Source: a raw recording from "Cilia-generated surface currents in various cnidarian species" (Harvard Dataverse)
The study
The authors filmed live cnidarians of many groups (corals, anemones, corallimorpharians, zoanthids, octocorals, hydrozoans, jellyfish and others) after adding fluorescent beads, to trace any water movement along the body surface and study surface currents made by cilia. There are usually three specimens or colonies per species; no treatments or controls are recorded.

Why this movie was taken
It is one recording of this survey, colony #1 of Agaricia lamarcki, a plate-forming stony coral with thin tissue over a ridged skeleton. A concentrated suspension of 63-75 µm beads was applied at an unrecorded time. Beads are bright dots or clumps, or discs when out of focus. Cilia are not labelled and no tissue stain is recorded; tints depend on the red fluorescence lighting. Single magnified colour view; the round black border is the edge of the optics. Orientation is unknown. About 21 µm per pixel (inferred). The 300 frames, 0.1 s apart, cover 26.0 to 55.9 s of a 69 s video; one frame in three was kept and the image shrunk 4.5-fold. Beads may also move by sinking, leftover flow or the animal's own movements, and can stick in mucus; whole-view shifts or focus changes can come from the operator.

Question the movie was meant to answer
Do beads move along the coral surface, and if so where, in what direction and how fast?

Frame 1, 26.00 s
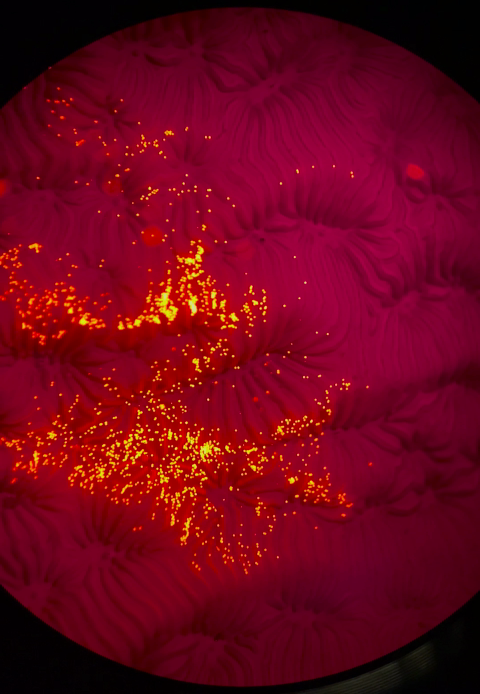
The colony is a sheet of interconnected polyps stretched thinly over its skeleton. Fine septocostae run continuously from one polyp to the next, and the dark radiating centres lying in valleys between raised folds are probably the calices, each with a mouth at its middle. In stony corals generally, the epidermis is densely ciliated and secretes mucus; the beating cilia drive a thin layer of water and mucus that can carry food to mouths or clear sediment off the colony. *Agaricia* has very reduced tentacles, and none are visibly extended here, so cilia and mucus probably do much of its particle handling. The beads test whether that transport operates, along which routes and how fast, although sinking or leftover flow could also move them.

At this moment the load is patchy. Most beads occupy two broad bands across the folds, with clumps and short rows partly following the septocostae, while much of the colony is bare. Clumping could reflect mucus binding or simply uneven delivery. Several calyx centres hold few beads even beside dense patches, so there is no obvious gathering at mouths yet. A few large blurred discs are probably beads still suspended above the tissue. A single frame cannot show direction or cilia at work.

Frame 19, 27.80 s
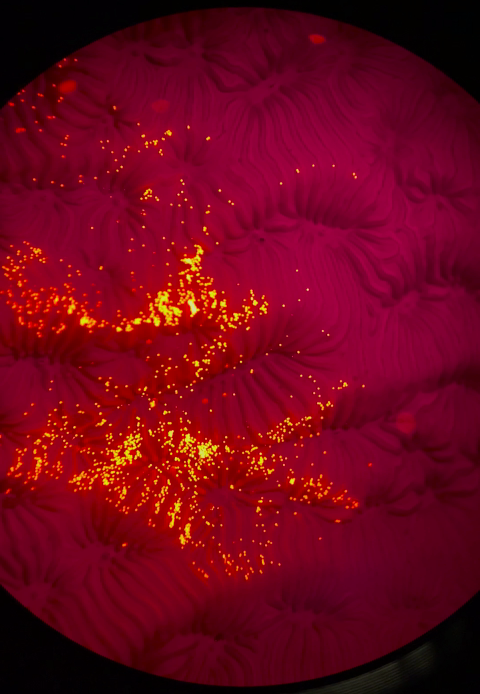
The colony sits beneath a brisk water current while beads near its tissue move far more slowly. The large out-of-focus beads confirm that they are suspended: they cross folds and calices on nearly parallel paths at roughly 2 mm/s. That coherence, regardless of the relief below, suggests bulk or leftover flow more than cilia-guided transport. Closer to the coral, scattered loose beads travel at only about 0.5-0.7 mm/s on a heading turned roughly 50° from that stream, as slower, sheared water near the surface could explain.

Most clumps on the folds barely move, probably held by mucus or friction. The tissue between the middle calyx and the patch's outer margin behaves differently: beads all over these septocostae stream outward together at roughly 0.1-0.2 mm/s, largely against the overhead current, and the patch looks more streaked along them. Ciliary transport is a good candidate there, but sliding downslope or a local eddy remains possible. No bead visibly enters a mouth.

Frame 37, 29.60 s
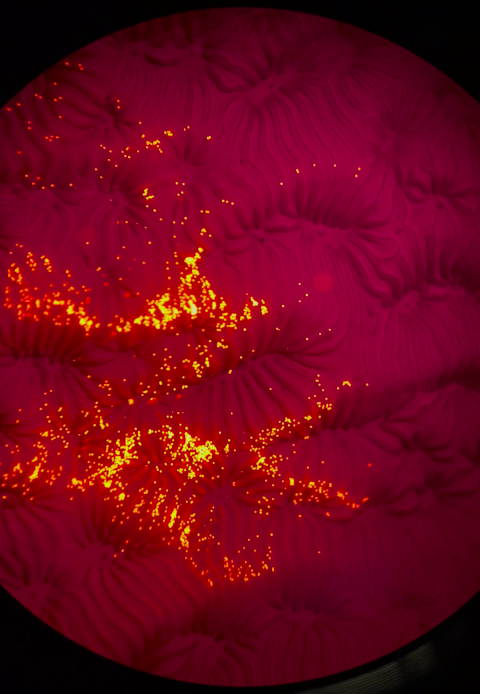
The polyps in the larger patch appear to be clearing beads from around their mouths and carrying them outward along the septocostae. Tissue around at least one calyx centre is barer than before. Beyond it, beads on the outer septocostae have thinned, leaving a sharper arc at the patch margin: trailing beads still move at about 0.15 mm/s while the leading ones advance at only 0.07-0.1 mm/s, so the arc is being compressed. Others at the far tip of the patch creep out in a different direction at roughly 0.1 mm/s.

A suspended bead overhead travels at about 1.9 mm/s, nearly opposite to the arc's advance, so this current cannot simply be dragging the arc along. The clearing is lopsided, however: beads leave the middle calyx strongly toward the outer margin and weakly to one side, while on the opposite flanks they drift toward it and into a dense clump. A slow common drift is probably superimposed on the outward flow. Downslope sliding and local eddies remain possible, but outward ciliary beating, perhaps moving a mucus film, fits best.

The dense clumps on the upper fold hardly shift, perhaps because mucus holds them or opposing flows meet there. No bead visibly enters a mouth, so this looks more like cleaning than feeding.

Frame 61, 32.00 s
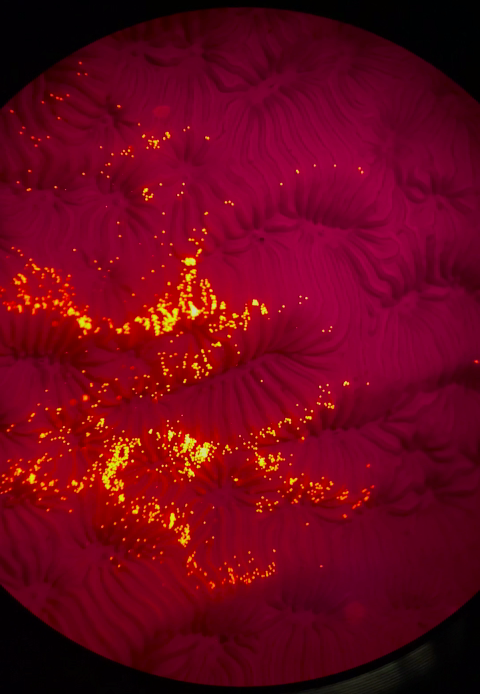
The polyps keep clearing their own discs, and the beads they push outward now seem to collect along borders between them. Around the calyx in the middle of the larger patch, beads that were spread over the septocostae have thinned, while a diffuse cloud on one side has condensed into a narrow, dense arc.

At the outer margin, the leading beads have slowed to roughly 0.05 mm/s, while stragglers behind them still advance along the septocostae at about 0.15 mm/s and close the gap. Fast transport near a calyx and stalling farther out would fit two polyps' outward ciliary currents meeting and cancelling, though mucus or a rise in the skeleton could also hold the beads. The border is leaky: several loose beads have crossed it and come within about 0.2-0.6 mm of the neighbouring calyx centre.

Beside the lower fold, one bead has just completed a closed loop about 0.5 by 0.25 mm in roughly 6 s, ending where it began. A through-current cannot do that, so a small standing eddy sits there. Cilia create such vortices in other corals (PMC7200650, PMC13319206), and flow over the relief is the alternative. Water overhead still carries suspended beads at about 2 mm/s. The upper clumps barely shift, and no bead visibly enters a mouth.

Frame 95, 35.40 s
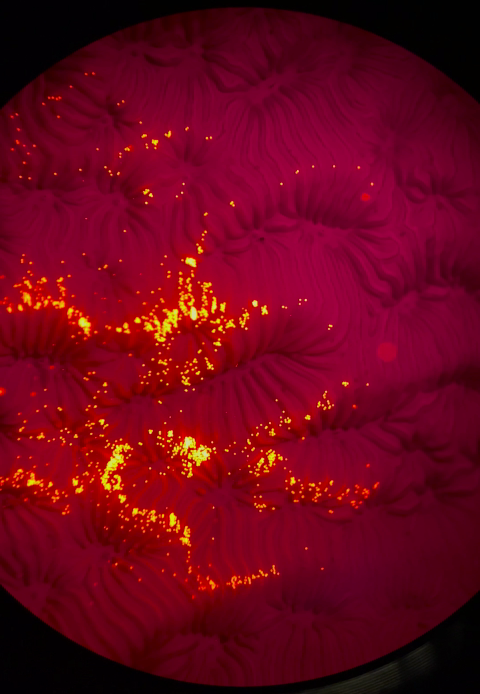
The polyps' outward transport continues to pile beads at the same borders. At the outer margin, trailing beads keep advancing along the septocostae at roughly 0.1 mm/s while the front hardly moves, so the arc has collapsed into a line only a bead or two wide. Beads that had strayed toward the neighbouring calyx now turn and head back out from it. That return supports opposed ciliary currents from neighbouring polyps meeting at the border, although a skeletal rise or mucus could also stop beads. Around the middle calyx, the flanking clumps tighten slightly and its disc stays nearly bare.

Not all transport is clearing. Loose beads below the upper fold move toward the next valley on one side at about 0.04 mm/s, while those beside them move back toward the fold at a similar speed, so they are circulating more than sliding downslope. A small calyx just above the left fold even receives a bead, which travels about 1 mm along the surface at 0.1 mm/s and stops at its centre; it stays visible rather than vanishing into a mouth.

Sharper suspended beads travel at about 1.0-1.2 mm/s and more blurred ones at 1.4-1.8 mm/s, on headings that differ by up to some 50°. The overhead water is thus sheared, and local eddies remain plausible.

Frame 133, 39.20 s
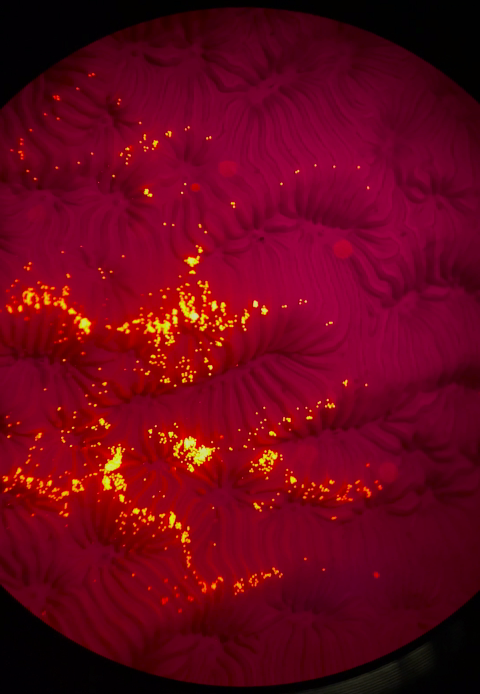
The polyps keep sweeping their discs and packing beads into the same borders, now as compact clumps. Beside the middle calyx, the curled arc has contracted into two dense knots, and loose beads have gathered into the clumps on its other flank. On the fold at the colony's left, stragglers have closed up into a tighter band. The outer line holds its position but has broken into small groups, as expected where opposed ciliary flows meet, with mucus perhaps binding the beads.

A neighbouring polyp shows similar outward transport: slightly blurred beads leave the region of its calyx roughly along its septocostae, at about 0.1-0.2 mm/s, and gather near the outer line's end. Their blur suggests they ride just above the tissue, so a near-surface eddy could contribute.

The loose beads below the upper fold keep moving at about 0.08 mm/s but make almost no headway toward the next valley; they turn sideways and curl back, mostly in the same sense. A slow surface eddy explains this better than downslope sliding. The small calyx above the left fold gains another bead from the slope above, and a few now rest around its centre, so transport there runs inward. Suspended beads still pass at about 1.0-1.9 mm/s, and none visibly enters a mouth.

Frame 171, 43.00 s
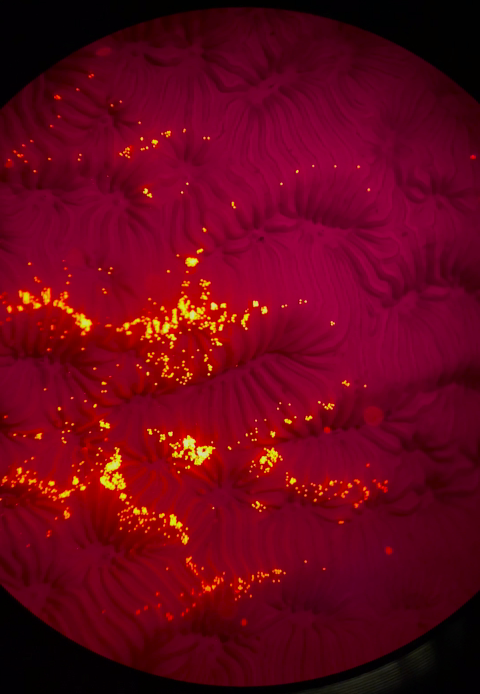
The polyps are still sorting beads, with surface transport little slower than before, and stragglers now move between established borders. The string linking the clumps beside the middle calyx to the outer line has parted: its lower beads moved toward the line at roughly 0.1 mm/s while the upper beads stayed with their clump. Flow probably diverges at that gap, although mucus holding the upper beads could produce the same split. Next to the neighbouring calyx, slightly blurred beads leaving its septocostae are drawing out into a loose row that extends the outer line.

The small calyx above the left fold passes beads on as well as receiving them: two that had rested around its centre leave downslope while another arrives from above. They may be sliding, or riding a surface flow that crosses this polyp instead of leaving it on all sides.

The band farther along the fold shifts little, with a few edge beads creeping outward at about 0.06 mm/s. Meanwhile suspended beads cross these borders on straight paths at about 0.9-1.0 mm/s without slowing or turning, and more blurred ones move at 1.5-1.9 mm/s on another heading. The sorting therefore seems confined to a thin layer at the tissue, as expected for cilia and mucus. Most calyx centres stay nearly bare, and no bead visibly enters a mouth.

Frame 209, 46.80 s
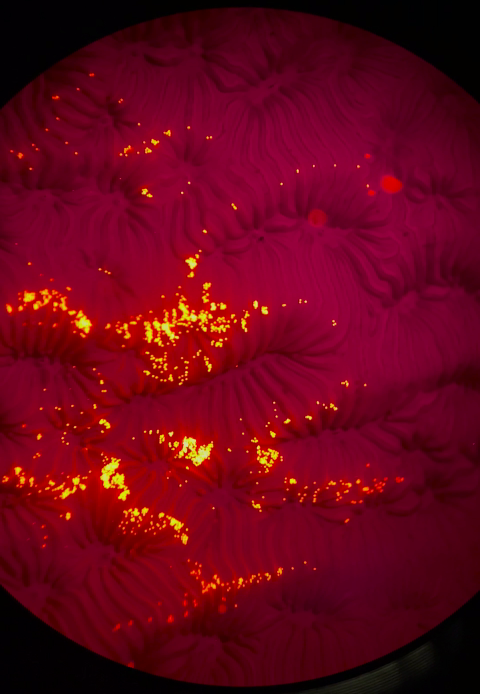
The polyps now mainly maintain and stretch the borders they have built, and the bead band along the lower fold gives good evidence that the current overhead is not what moves it. Its outermost beads keep advancing along the fold at about 0.1 mm/s, narrowing the band's end to a thin row, while suspended beads pass nearby in roughly the opposite direction at 1-1.9 mm/s. In the valley beside it, the lone bead keeps circling its small closed loop, now about once every 4.5 s. Cilia, perhaps moving a mucus film, best explain both, but a local return eddy over the relief remains possible.

Near the neighbouring calyx, the loose row tightens into a line. However, the blurred beads noted earlier are not all settling there: those at the other end drift on at about 0.2 mm/s, roughly with the slower suspended beads, so slow water near the surface may be carrying them.

A sparse row on an upper fold barely shifts as suspended beads pass at 0.8-1.9 mm/s, the sharper ones slowest, consistent with shear toward the tissue. Three beads stay parked around the centre of the small calyx above the left fold, and none visibly enters a mouth.

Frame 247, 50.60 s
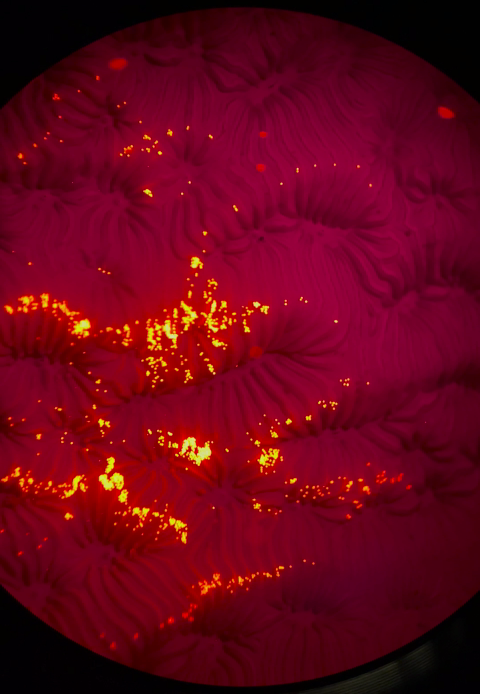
The polyps are still sorting beads between the borders. On the upper fold, the broad bead mass is opening into separate streaks along the septocostae, with barer lanes between them. That fits cilia moving beads and mucus at different rates on ridges and in grooves, although settling into the grooves could add to it. Below, beads beside the middle calyx draw together from a loose band into a narrower border, and the spur behind the outer line folds into it at roughly 0.1-0.2 mm/s, again consistent with converging surface flows.

The lower fold's band still creeps outward at its tip, at about 0.08 mm/s. Blurred beads beyond the outer line keep drifting as before, so near-surface water probably carries them. Suspended beads cross the colony at about 0.8-2.3 mm/s, the fastest near the end of this interval, while the sparse upper row stays put. That row shows the current does not dislodge beads held on the tissue, though it could still influence looser ones. No bead visibly enters a mouth.

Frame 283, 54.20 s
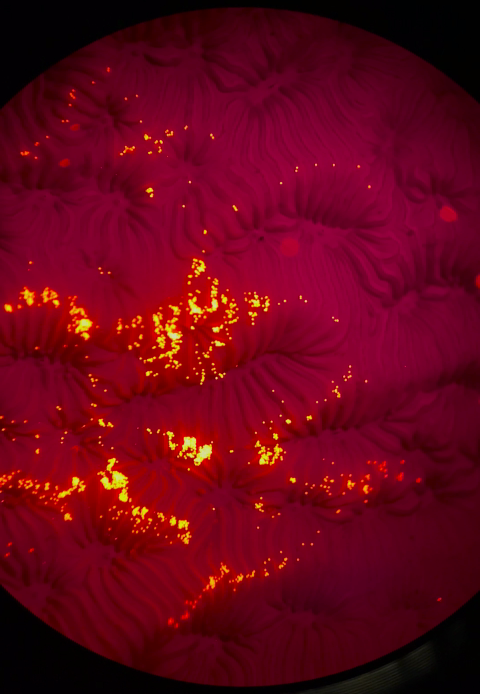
Beads on polyps across most of the colony change direction almost together, which points to the water just above the tissue more than to any one polyp. Until about 50 s the moving beads had a slight common drift, roughly opposite to the new one. From about 51 s they turn the other way, first on the upper fold and near the colony's upper margin, then by about 53 s along the outer line. By the end of the interval roughly three-quarters of moving beads share the new component, typically adding 0.05-0.1 mm/s. Beads lying firmly on the tissue, such as the sparse upper row, stay put, so the view itself has not shifted.

This common shift explains several local changes: beads at the lower fold's tip move across the fold and fan out, the outer line's end lifts away from the line, and the broad upper mass is pushed sideways. Even the loose blurred beads beyond the outer line stop drifting away and begin to return. A reversal of slow near-surface water fits best; neighbouring polyps all altering their beat in step is less likely.

Suspended beads overhead surge to about 2.2 mm/s early on, then slow to about 1.3-1.5 mm/s. Their heading is not that of the shift, so a return flow beneath the stream is a possible cause. Meanwhile one bead keeps circling beside the lower fold, evidence that local eddies persist. No bead visibly enters a mouth.

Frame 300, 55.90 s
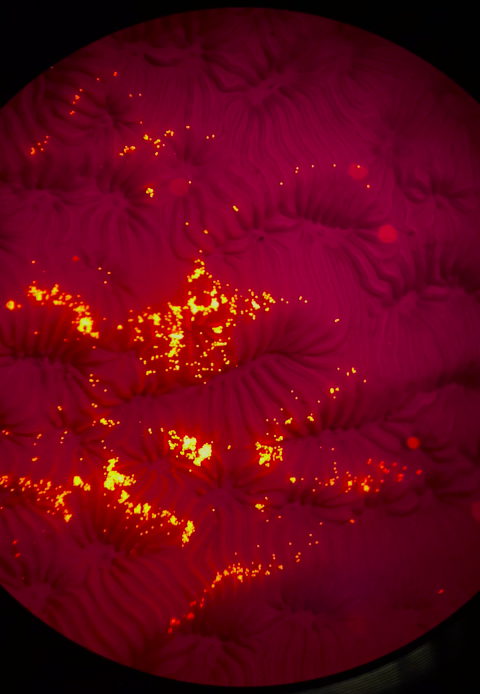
The surface drift that reversed across the colony persists, and it now reshapes borders built earlier. Most moving beads, from the upper margin to the outer line, carry the same added motion of roughly 0.05-0.1 mm/s, partly against the suspended beads overhead, while the sparse row and other held beads stay put. The small groups near the upper margin move toward a nearby calyx at about 0.1-0.15 mm/s, but beads elsewhere move the same way whatever side of a calyx they lie on. This is therefore poor evidence for transport toward that mouth.

The outer line shears along its length and loses beads from its end, the upper mass spreads around its calyx, and on the left fold beads spread between the clumps into a looser arc. Beads around the middle calyx and in its densest clumps shift much less, perhaps because mucus holds them or local ciliary flow still dominates. The lone bead beside the lower fold completes another loop of its orbit, undisturbed.

Suspended beads travel at about 1.2-1.7 mm/s on similar headings, with a sharper one at 1.0 mm/s diverging from them. Surface transport remains roughly tenfold slower. Local routes and eddies fit cilia and mucus, but the shared drift shows that water movement contributes too. No bead visibly enters a mouth.

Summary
The colony behaves as a sheet of neighbouring polyps that move particles over their surface at about 0.05-0.25 mm/s, probably using cilia and mucus, with slow near-surface water adding to it. At 26.0 s beads lay in broad, diffuse bands. From then to 32.0 s, beads around the middle calyx moved outward along the septocostae, most strongly toward the outer margin, and gathered into arcs. Some crossed toward the neighbouring calyx and were turned back out by 35.4 s. By 35.4-39.2 s the arcs had become lines and compact clumps between calyces, probably where opposed flows meet or mucus holds beads. Sorting continued to about 50 s: stragglers joined borders, the upper mass opened into streaks, and the lower fold's band kept extending. From about 51 s most moving beads across the colony reversed their slight common drift, bending or loosening several borders. Suspended beads crossed at about 0.8-2.3 mm/s throughout. No bead visibly entered a mouth, although one small calyx held two or three at its centre.

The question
Yes, with limits on the cause. Beads move along the surface, mostly outward from several calyces along septocostae toward borders, and along the lower fold. Comparing 26.0, 32.0 and 39.2 s shows the clearing and gathering. From 26.0 to 54.5 s the lower band's tip advanced about 1.5 mm, averaging 0.05 mm/s; typical moving beads travelled at 0.05-0.2 mm/s. Movement against the overhead current, and held beads that stay put in a steady view, argue against bulk drag or a whole-view shift. Direction varies: a slow common drift is superimposed and reverses near 51 s, and beads reach one small calyx from the slope above. Cilia were not seen, near-surface water and sliding are not excluded, and speeds depend on an inferred scale.

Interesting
Beads collect between calyces, and strays approaching the neighbouring calyx are sent back, suggesting that each polyp clears its own territory and opposed flows meet at the edges. I am fairly confident of the pattern, less so of the cause; a second colony in this survey also gathers beads into such borders. High-speed imaging of ciliary beat direction, with tracking over the skeletal relief and in tissue with cilia arrested, would separate flow from topography.

One bead beside the lower fold circles a loop about 0.5 by 0.25 mm six times in 30 s, even through the late reversal. In black corals, ciliary vortices of about 0.5 mm form between neighbouring polyps (PMC13319206). A standing ciliary eddy is likely here too; it should vanish if cilia are arrested but persist if ambient flow over the ridges drives it.

Nearly all regions change drift together near 51 s, just after the overhead stream surges, so some surface motion is probably water-driven. Repeating the test in still, covered water would show how much transport belongs to the coral. Offering food-coated and plain beads would then test whether the small calyx that receives beads is feeding or merely lies in their path.

